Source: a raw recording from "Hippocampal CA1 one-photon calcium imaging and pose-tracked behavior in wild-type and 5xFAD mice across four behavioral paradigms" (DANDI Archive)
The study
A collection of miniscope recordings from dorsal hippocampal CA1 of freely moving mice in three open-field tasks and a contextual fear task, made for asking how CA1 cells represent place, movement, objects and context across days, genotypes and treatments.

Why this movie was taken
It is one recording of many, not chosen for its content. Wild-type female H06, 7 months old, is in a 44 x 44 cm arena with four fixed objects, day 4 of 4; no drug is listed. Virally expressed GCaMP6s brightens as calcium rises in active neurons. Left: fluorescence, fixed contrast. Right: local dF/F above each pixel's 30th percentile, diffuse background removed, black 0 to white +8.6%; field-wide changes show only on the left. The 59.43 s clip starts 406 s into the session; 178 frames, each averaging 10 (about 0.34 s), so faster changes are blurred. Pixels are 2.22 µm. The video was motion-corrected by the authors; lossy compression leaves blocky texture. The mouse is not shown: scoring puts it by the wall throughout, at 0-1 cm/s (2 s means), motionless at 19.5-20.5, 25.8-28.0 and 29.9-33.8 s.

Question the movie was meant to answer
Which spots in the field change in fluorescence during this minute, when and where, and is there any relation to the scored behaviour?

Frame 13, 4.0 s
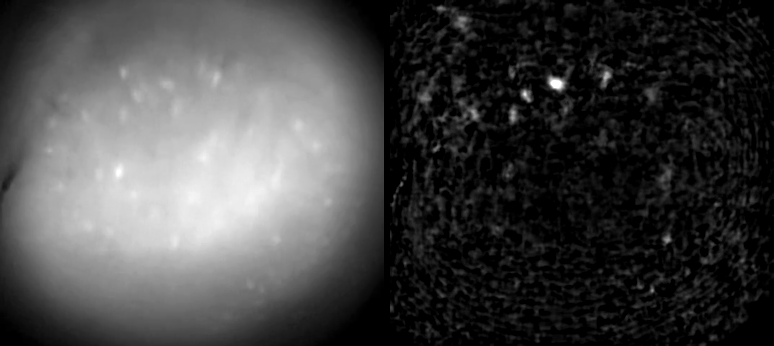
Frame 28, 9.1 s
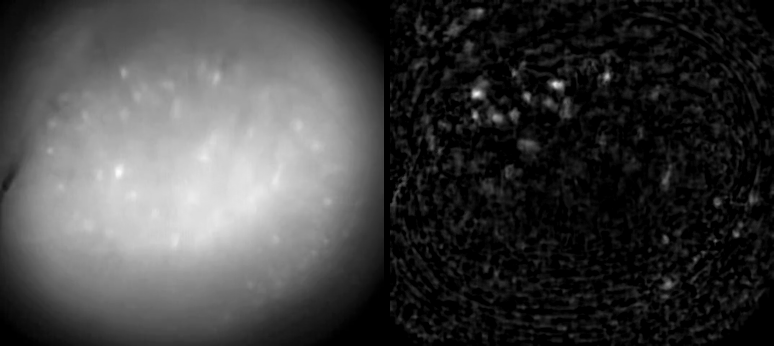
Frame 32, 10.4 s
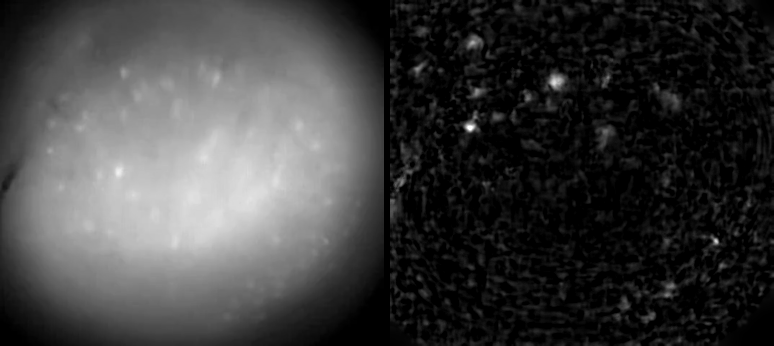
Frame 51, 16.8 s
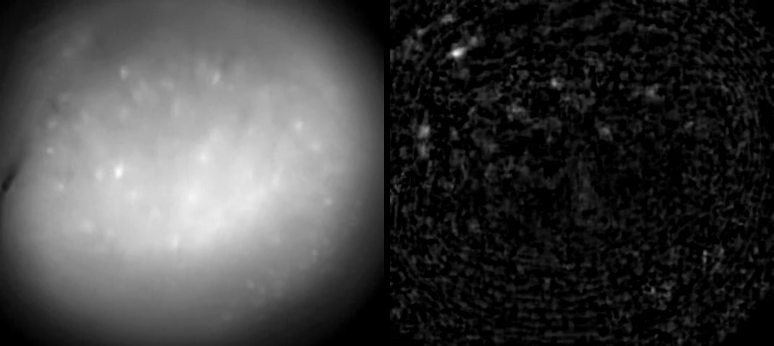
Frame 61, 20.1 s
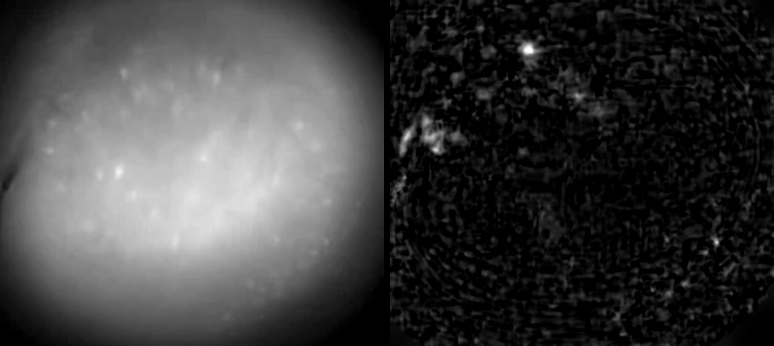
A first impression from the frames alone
The same set of cells appears to be active in two epochs about 28 s apart, led by a different strong cell each time. The notes treat the early neighbours and the 37-43 s core as separate sets. By eye on the contact sheets, three compact sites lit at 1.7-10 s sit at the same places relative to each other as three core members at 38.6-43.3 s. The cell on the dominant cell's far side at 1.7-8.4 s matches one of the 'distant pair'. The inner cell of 4.7 s and a faint blurred source of 5-9 s also have matches at 40-46 s. The trio is largely absent in the sampled frames between about 13 and 36 s. The early dominant cell is not evident in the second epoch, and the strong core cell is not evident in the first. This could be reactivation of a coactive CA1 ensemble with a changed leader, with the mouse slow by the wall both times. The weak point is that both epochs include a rise in raw glow and some sites are bright at rest, so a focus or glow change could reveal the same in-focus cells twice. The trio is not evident at 16.8, 52.4 or 59.4 s, when glow also rose, which argues against glow alone.

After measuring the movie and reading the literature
Four hippocampal cells brighten together, on two days
In one mouse sitting almost still by a wall, four nerve cells brightened together in two spells about half a minute apart, and the same four also rose and fell together in a clip from two days earlier when the mouse was walking, so they look like a lasting group rather than a memory replayed with a new leader; why they move together was not tested.

Missing tests first: position, heading, fine head motion, cell identity and the rest of the session were not available, so cause, cell type and replay are untested. Two tests went against a broad claim: the ten sources shared by both epochs are not a significant group on day 2 [32], and a blind search for similar groups succeeded in only 1 of 6 movies [20,33].

What remains is narrow and solid. Four of four named cells return to within 2 µm in the second epoch [13], each rising 5-9 units in both against noise near 0.5 [7]. Ten of 78 blind sources rise in both, where shifted traces give fewer than one [12]. The early bright cell and the later core each belong to one epoch only [7].

The useful test was the same mouse two days earlier, walking. The field aligns directly (correlation 0.88 [14]) and the same four cells rise and fall together (r 0.78; 0.67 without glow [16]). Removing local surround, coarse speed and drift leaves 0.53, and a 2-s high-pass leaves 0.40, above every one of 126 quartets from bright cells in the same region [32]. The early cell and the core do not belong to the group [16]. So the recurrence reflects a standing relationship between particular cells, not a pattern peculiar to this minute.

Could processing have made it? Averaging to 0.34 s hides order and fast synchrony, so no claim is made about either. One-photon projection mixes in out-of-focus light; the surround was subtracted and regressed, but in the main clip three of three bright neighbours share part of the rise [32], so some of it there is regional. The background-subtracted panel was not relied on: sizes come from the raw panel. Clipping (0.2% of pixels, epoch 2) misses the four cells [12]. Motion is at most 0.2 px [7]. The excerpt cuts off the start of the first epoch, so only in the second does a strong cell come first, by 0.7-1.4 s, together with the glow [12].

Meaning (inferred): glow follows speed in six of six movies [14,33] and the scored stillness falls between the epochs, which suggests movement or arousal. But none of the four cells is significantly speed-related here [14], and their coactivity outlives removal of coarse speed [32]. Interneurons are a candidate, since CA1 interneurons are more mutually correlated than pyramidal cells [24] and brighter and slower [27]; trace shape supports this on day 2 but not for T1 and T2 in the main clip [20].

Verdict: recurrence confirmed for four cells in one mouse; lasting group supported; changed leader and reactivation not supported. Nearest known is PMC11501041, with PMC10842170 for coactivity across days; little is left as new.

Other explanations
1) Focus or glow unveiling the same in-focus cells, about 10%. Against: source-free texture gain 1.000 / 1.003 / 0.983 (epoch 1, gap, epoch 2), no sharpening; residual r 0.61 after glow and focus (null 95% 0.15) [15]; day-2 regional controls [32]. For: a whole-field sharpness index removes the overlap (0 of 78) [12], though it contains the cells; texture gain falls with glow (r -0.70), so it is an imperfect focus index [15]; in the main clip 3 of 3 bright neighbours correlate with the quartet (0.49-0.59; 0.19-0.39 after 2-s high-pass) [32], so part of the rise there is regional; bright (123,73) rises slightly in both epochs (26.5 / 24.6 / 26.6), while (174,242) and (297,125) barely change [15].
2) Residual motion: shifts up to 0.2 px [7]; unlikely.
3) Pyramidal ensemble reactivated with a new leader, about 8%: nothing marks replay; coactivity is also there while walking; epoch-1 onset unseen.
4) Shared place field or heading, about 15%: needs position and heading, not available.
5) Chance overlap of slow traces: excluded for the four [16,32], not for the ten.

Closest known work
NEAREST: PMC11501041 (opened, passages [24]): CA1 interneurons have higher pairwise correlations than pyramidal cells, at rest and in locomotion. Same: a mutually correlated subset across states. Differs: two-photon, treadmill, identified cells. Left as new: only that four particular unidentified cells keep this across two days in a freely moving mouse.
PMC10842170 (opened, passages [26]): CA1 miniscope; pairwise cofiring changes less than place fields and is modestly recurrent. Already covers coactivity outlasting a session. Differs: 1-s coactivity in large ensembles.
PMC9209472 (opened, passages [27]): CA1 miniscope; VGAT cells have higher baseline, wider peaks and speed coding stable between days; no recurring group in the passages read.
PMC10808551 (opened, passages [30]): 63.7% of CA1 PV and 56.6% of SOM cells rise with running speed and often lack discrete transients.
PMC13400744 (opened, passages [23]): active against quiet immobility modulates CA1 cells; electrophysiology, head-fixed.
PMC6850773 (listing only, not opened [22]).

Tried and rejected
Script failed on a missing module [1]. Whole-field sharpness regressor removed the overlap (0 of 78) [12]; it includes the cells, and the source-free version did not [15]. Glow-matched comparison favours activity (T1-T3 14-18 in the epochs, 9.4-11.8 in the gap) but rests on 2 gap and 3 epoch-2 frames [15]. 'Glow-coupled bright cells form a clique', selected in one half and tested in the other: positive in 1 of 6 movies (main 0.61, 0.63), not significant in the other five, including day 2 (-0.03, 0.18) [20,33]. All ten both-epoch sources as a day-2 group: not significant (p=0.09) [32]. The four cells' speed relation in this clip: not significant [14]. On day 2 the automatic source list had no separate source within 7 px of T1; its position came from image registration [16]. T1 and T2 skew in the main clip is unremarkable (percentiles 72, 53), against a uniform interneuron-like shape; on day 2 all four are at 2-34 [20].

